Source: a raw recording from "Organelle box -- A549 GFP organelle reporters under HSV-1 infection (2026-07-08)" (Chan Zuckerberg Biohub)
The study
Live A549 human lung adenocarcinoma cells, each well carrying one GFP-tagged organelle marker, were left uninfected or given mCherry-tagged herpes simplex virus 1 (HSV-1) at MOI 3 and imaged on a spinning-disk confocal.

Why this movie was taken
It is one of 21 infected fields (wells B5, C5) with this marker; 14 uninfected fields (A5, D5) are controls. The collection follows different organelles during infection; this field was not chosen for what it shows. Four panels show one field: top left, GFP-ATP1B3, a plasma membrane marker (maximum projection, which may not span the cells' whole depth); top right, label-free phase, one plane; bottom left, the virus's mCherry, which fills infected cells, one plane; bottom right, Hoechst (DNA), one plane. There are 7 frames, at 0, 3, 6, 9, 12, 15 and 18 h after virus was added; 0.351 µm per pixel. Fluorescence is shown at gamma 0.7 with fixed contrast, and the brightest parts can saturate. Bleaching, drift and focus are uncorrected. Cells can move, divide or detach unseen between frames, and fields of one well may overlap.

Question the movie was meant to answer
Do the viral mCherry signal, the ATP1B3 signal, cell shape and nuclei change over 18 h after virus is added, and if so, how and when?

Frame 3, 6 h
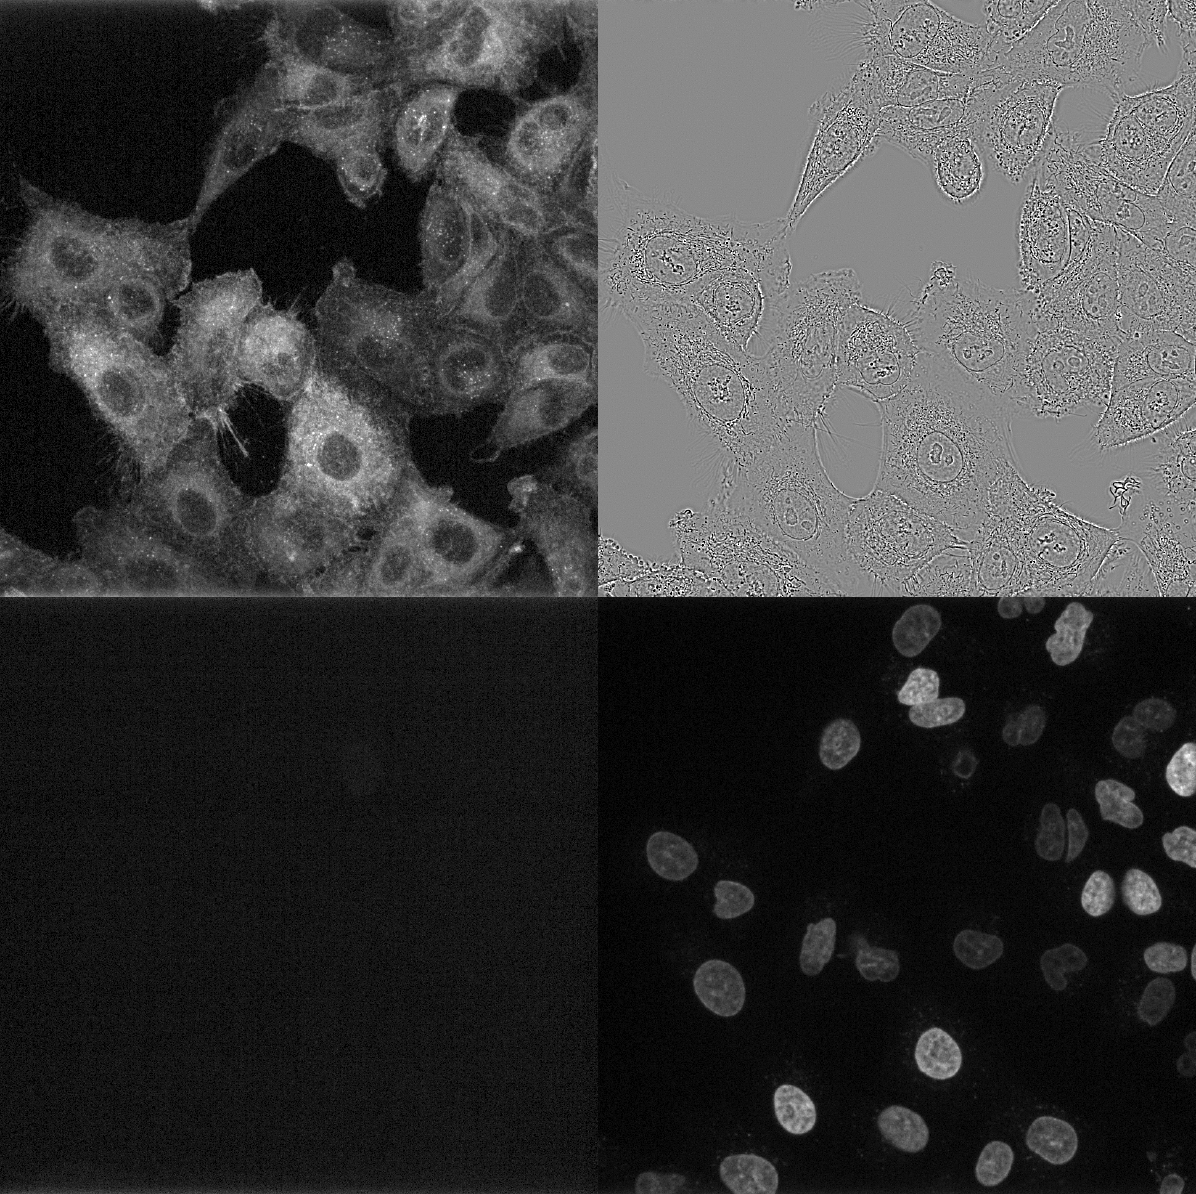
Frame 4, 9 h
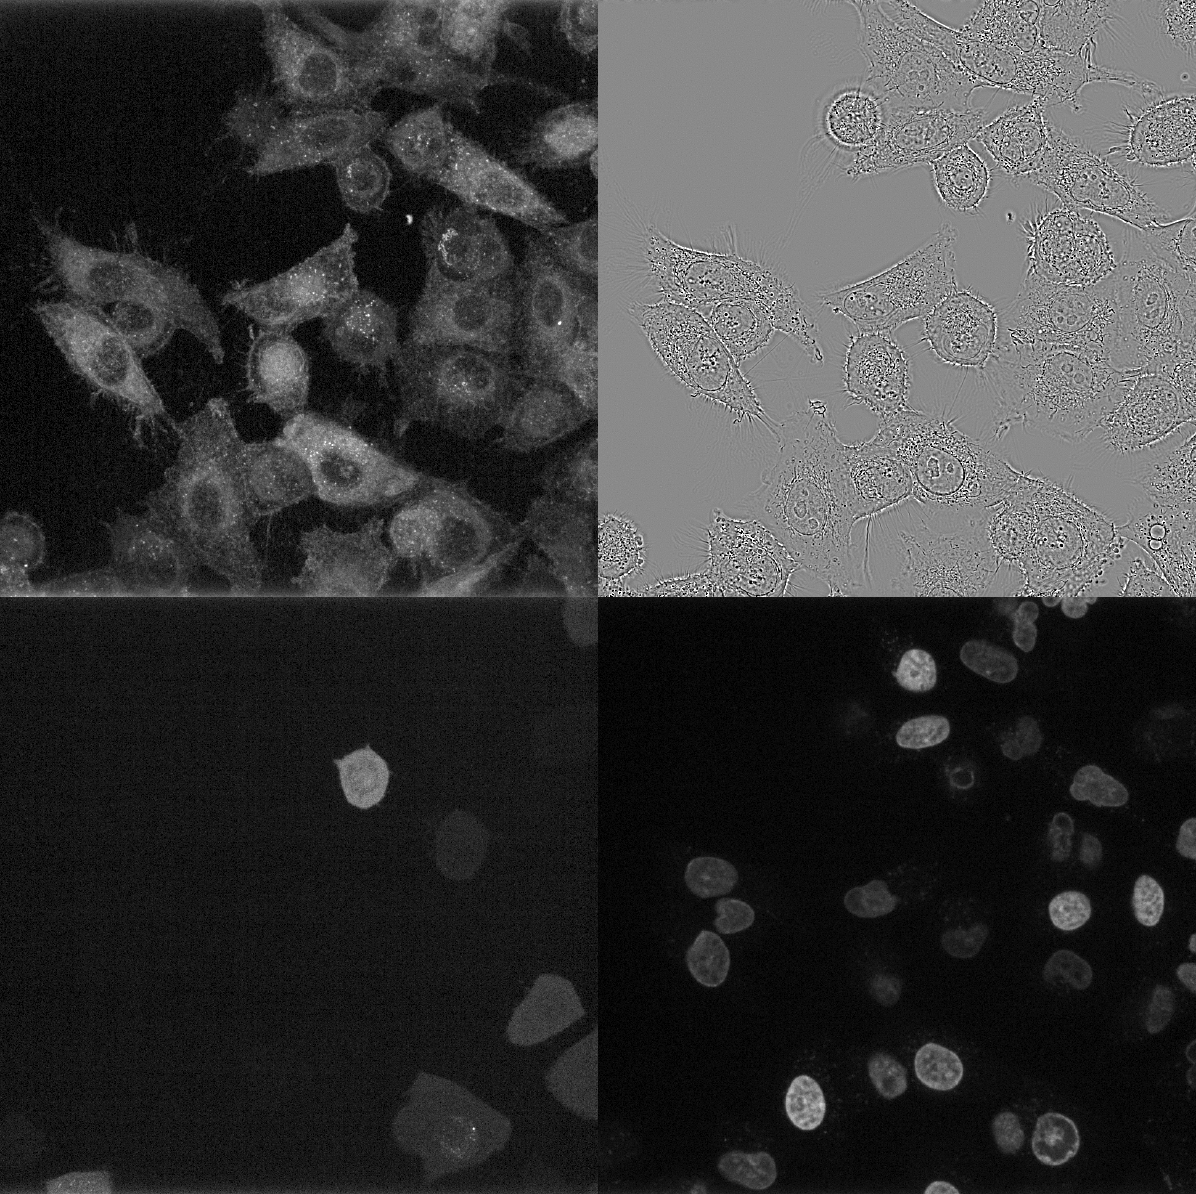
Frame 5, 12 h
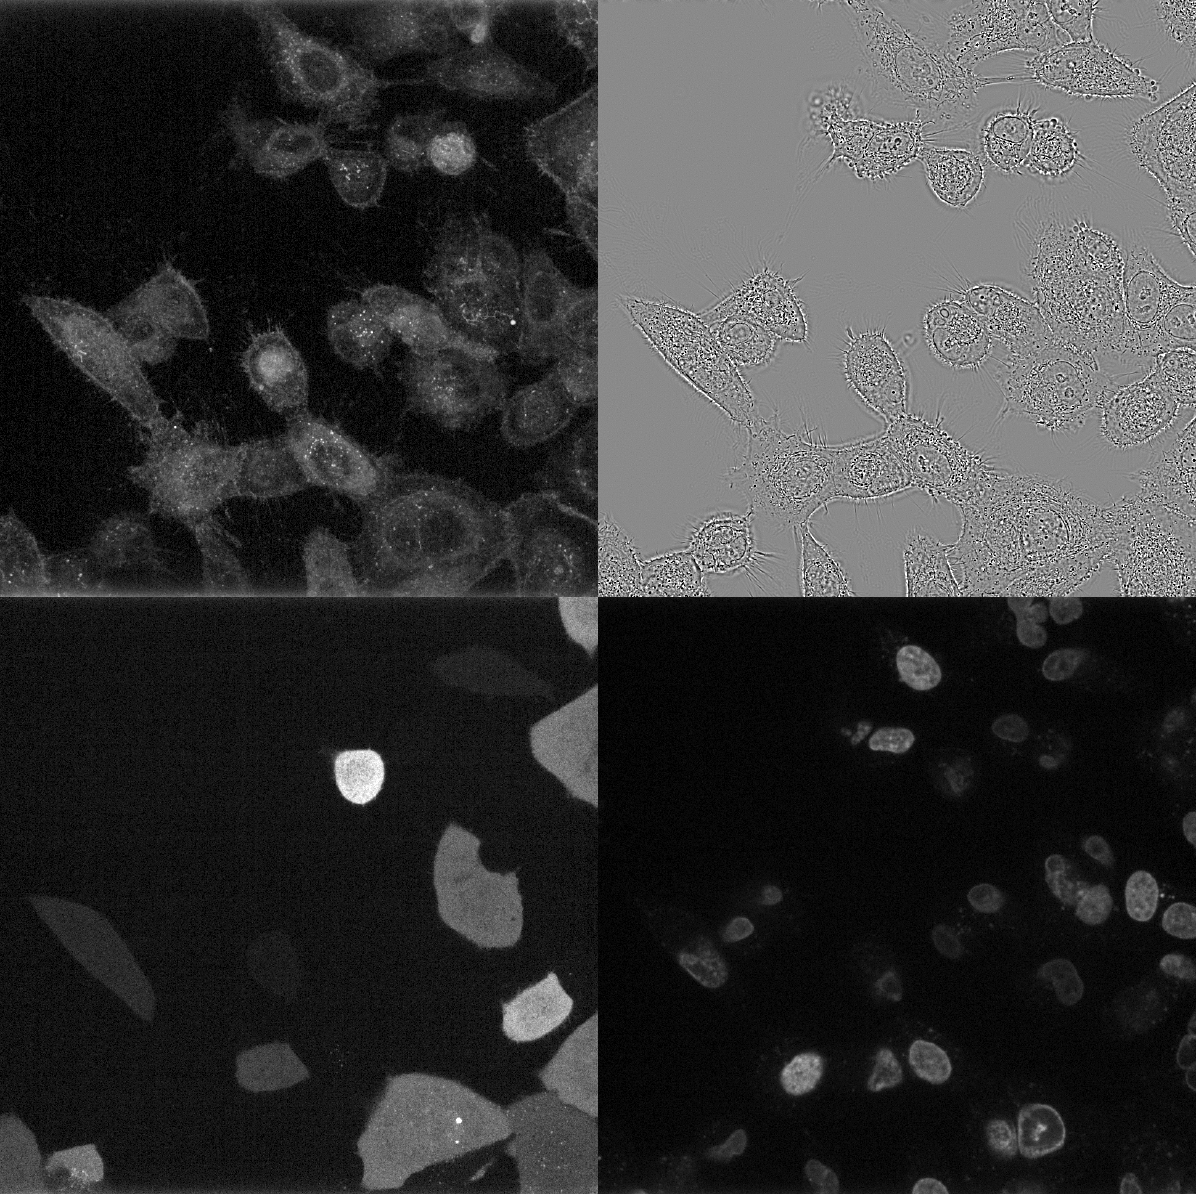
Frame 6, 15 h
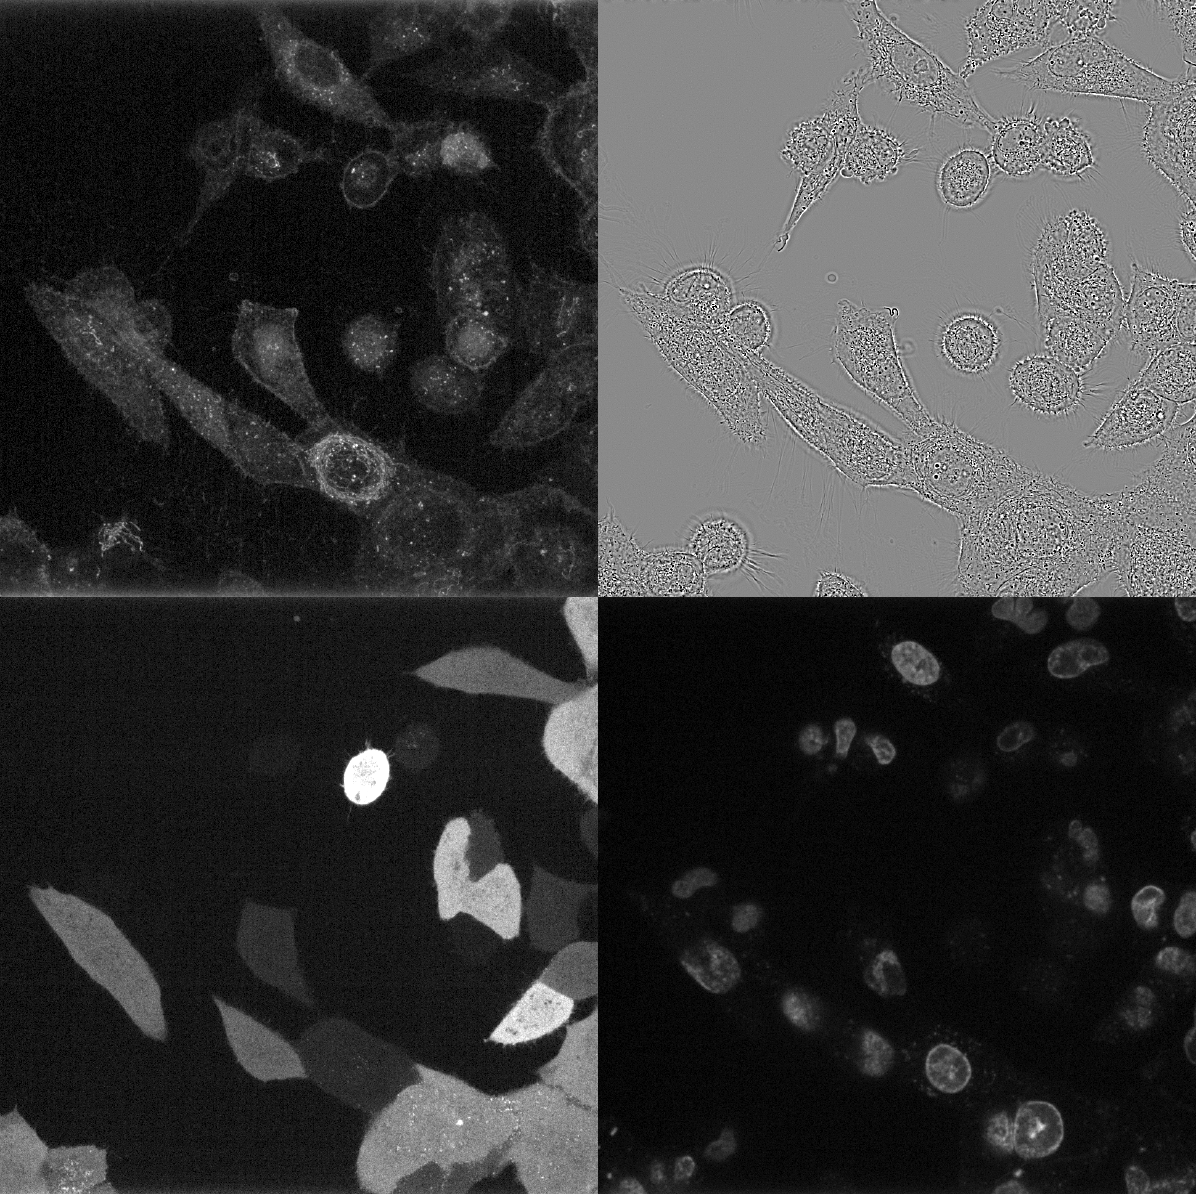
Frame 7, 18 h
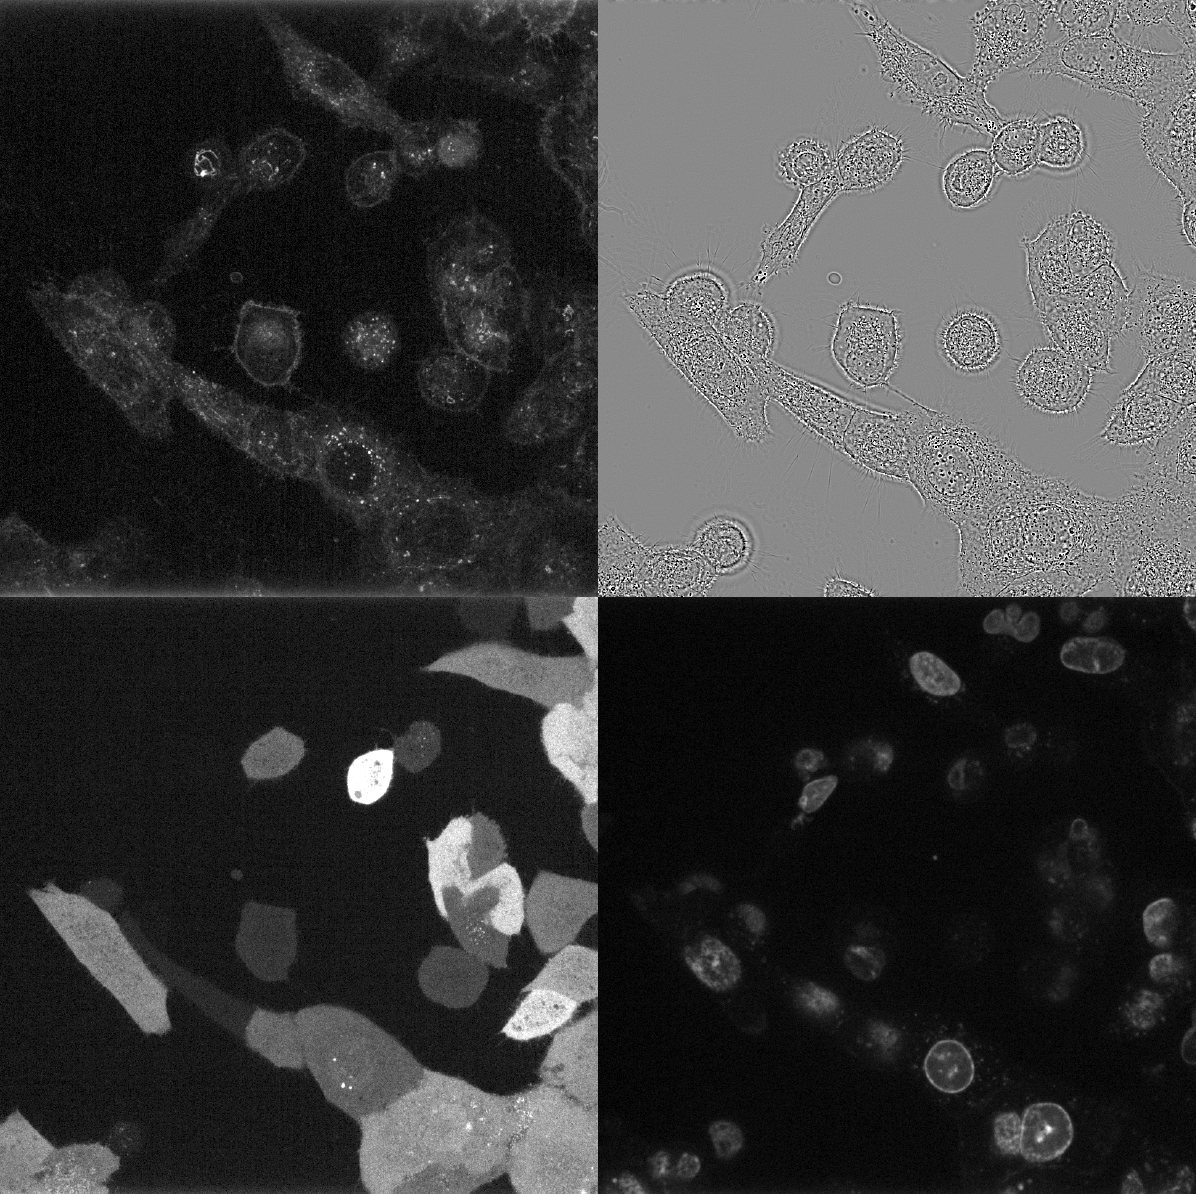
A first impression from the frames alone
ATP1B3 perinuclear ring becomes separate puncta as mCherry rises and DNA stays at the nuclear rim. Seen: this cell was mCherry-dark at 12 h. At 15 h it had faint mCherry, rim-lined DNA and a dense granular ATP1B3 ring. At 18 h it had more mCherry and separate puncta around the nucleus. The cell stayed spread, so rounding alone does not explain the ring. Established: HSV-1 replication compartments displace chromatin, and Golgi fragmentation is reported in other cell types. Inference: surface-bound cargo may pile up in one compartment and then scatter within about 3 h. The order nucleus versus ring is unresolved, since both are first seen at 15 h.

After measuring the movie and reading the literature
Membrane threads briefly encircle two infected cells' nuclei
In two lung cells in separate wells infected with herpes simplex virus, a tagged sodium-pump subunit was seen as bright threads around the nucleus in the one frame where viral fluorescence was still weak and DNA first lined the nuclear edge, and three hours later mainly scattered dots were left.

What cannot be tested comes first. There is no organelle, microtubule or surface-pulse label, no GFP z-stack, and only one frame every 3 h, so compartment, cause and mechanism stay open. The claim rests on two cells, in 2 of 4 infected movies from two wells, and 0 seen in 2 uninfected movies, judged by eye.

In the main cell, ATP1B3-GFP is a smooth fading pool with dots at 12 h, a meshwork of bright curved threads round the nucleus at 15 h, and separate dots at 18 h. The reader's 'granular ring' is thread-like when enlarged. Perinuclear signal went 45, 55, 27, a rise that bleaching cannot make. Thread length went 27, 287, 10 pixels. Dots were there before the ring, so conversion of ring into dots is not shown.

Nuclear mCherry was near background at 12 h, faint at 15 h and strong at 18 h. DNA rim against trough was 60/46, 66/34, 69/27. Which came first, ring or DNA rim, is unresolved.

The repeat, in C_5_7, shows threads with rim-lined DNA and low mCherry at 9 h, and mostly dots by 12 h. The different clock time favours infection stage over a plate-wide event.

Evidence against a general step: 0 of 50 crops of low-mCherry cells had a full ring, although that gallery also missed both ring cells. The repeat cell did not brighten when its ring appeared (89.7 to 73.6), and in the main cell relative texture rose steadily instead of peaking. Thread length is as high in bright uninfected cells (331 pixels) and in this cell at 0 h (301). An mCherry-dark infected-well cell has filaments too. No score separated ring cells from controls without limits chosen afterwards.

Could the projection make it? GFP is a maximum projection that may not span the cell, so surface folds, or a changed depth, could add threads over the nucleus. In-focus phase and DNA, and threads following the nuclear outline, make this less likely but do not exclude it. Display gamma was undone; saturation was three pixels.

The nearest paper opened is PMC7948757: in fibroblasts, microtubules and early endosomes gather around the juxtanuclear region as late genes start, then Golgi and endosomes scatter. PMC2882321 shows microtubule bundles encircling the nucleus and being dispersed. What is left as new is the ATP1B3 reporter and the encircling thread form, followed in two cells. The reader's inference is partly supported: gathering and loss are seen; blocked export, internalised pump and conversion into dots are untested. The record has no paper.

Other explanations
Numbers 1-3 are alternatives for which internal membrane it is; none can be tested here.
1. Endosomes filled from the surface (about 40%). For: HSV-1 glycoproteins are retrieved from the surface into recycling membranes (PMC8262985); early endosomes gather near the nucleus. Against: no surface label.
2. Golgi/TGN cargo, including blocked export (about 25%). For: late Golgi fragmentation; Rab6-Golgi tubules increase (PMC4345966). Against: Golgi reported to compact before fragmenting; increased Rab6 export argues against a simple block.
3. ER-retained reporter reshaped (about 20%). For: uninfected cells have a large smooth perinuclear pool and envelope lines. Against: discrete threads, then rapid loss.
4. Surface folds projected over the nucleus (about 10%). For: GFP is a maximum projection, and an mCherry-dark bright cell in C_5_13 at 9 h also has filaments, with 286 px of thread, close to the ring cells. Against: threads follow the nuclear outline.
5. Change of imaged depth or focus in the projection, in part (about 10%). For: projection may not span the cell; no z-stack here. Against: phase and DNA look in focus and neighbours do not show it. Bleaching, saturation or cell swap alone are unlikely.
6. Rare ordinary state of bright, spread cells unrelated to infection (about 10%). For: only 2 cells; thread length overlaps controls. Against: 0 of 380 uninfected cell-frames met a ring score, but its limits were set from the target afterwards, the C_5_7 repeat fails it too, and 4 of 5 infected hits were not this ring.

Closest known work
NEAREST, PMC7948757 (opened, passages read): timestamped HSV-1 in human fibroblasts. Microtubules bundle around the juxtanuclear region and early endosomes gather there at stages 2-3; Golgi and endosomes fragment and spread at stage 4; chromatin to the rim is cited as known. Same: stage, place, gather-then-scatter. Differs: fibroblasts, no ATP1B3 in the passages read, no encircling membrane threads described there. What is left as new: the ATP1B3 reporter and the thread-like, nucleus-encircling form followed in the same cell, in 2 cells.
PMC2882321 (opened, passages): microtubule bundles circumscribe the nucleus with RING-mutant ICP0; wild-type ICP0 disperses them to globular bodies. Similar geometry; tubulin and ICP0, not membrane; Vero cells.
PMC8262985 (opened, passages): recycling endocytic membranes as HSV-1 envelope source; CHMP4C loss gives long transferrin-receptor tubules radiating from the MTOC.
PMC4345966 (opened, passages): live GFP-Rab6 tubules in HSV-1 cells, running to the periphery.
PMC11265375 (opened, passages): gE retrieved from the surface to a perinuclear compartment in neuronal cells; epithelial assembly is dispersed.
PMC11760598 (search abstract only): Rab10 tubulation early in cytomegalovirus.
PMC7539533 (opened, word search): no ATP1A/ATP1B match. PMC13644772 (opened, word search): only V-ATPase hits. Their data tables were not checked.

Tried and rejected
- Automated ring/texture score on 855 nuclei in 6 movies: 0 of 380 control and 5 of 475 infected cell-frames hit, but limits were post hoc, the repeat cell fails, and other hits include mCherry-dark or differently patterned cells. Not used as a rate.
- Thread length: brightness-dependent; bright smooth control cells reach 331 px, and the target itself scores 301 px at 0 h. Used only for the 12-15-18 h step and the 9-12 h loss in C_5_7. The two ring cells rank first and second of 232 infected cell-frames at 9 h or later, with an mCherry-dark C_5_13 cell just behind (286 px).
- Low-mCherry gallery: 0 of 50 crops with a full ring; it missed both known ring cells, so it fails its positive control as a frequency estimate.
- Relative texture rises steadily and does not mark the ring frame.
- Annulus mCherry at 12 h contaminated by neighbours (4.5 against 2.1 in nucleus); nuclear value used.
- Rim/core DNA ratio confused by central chromatin body; replaced by radial profile.
- Ring-before-rim order and ring-to-puncta conversion: not resolvable at 3 h spacing.

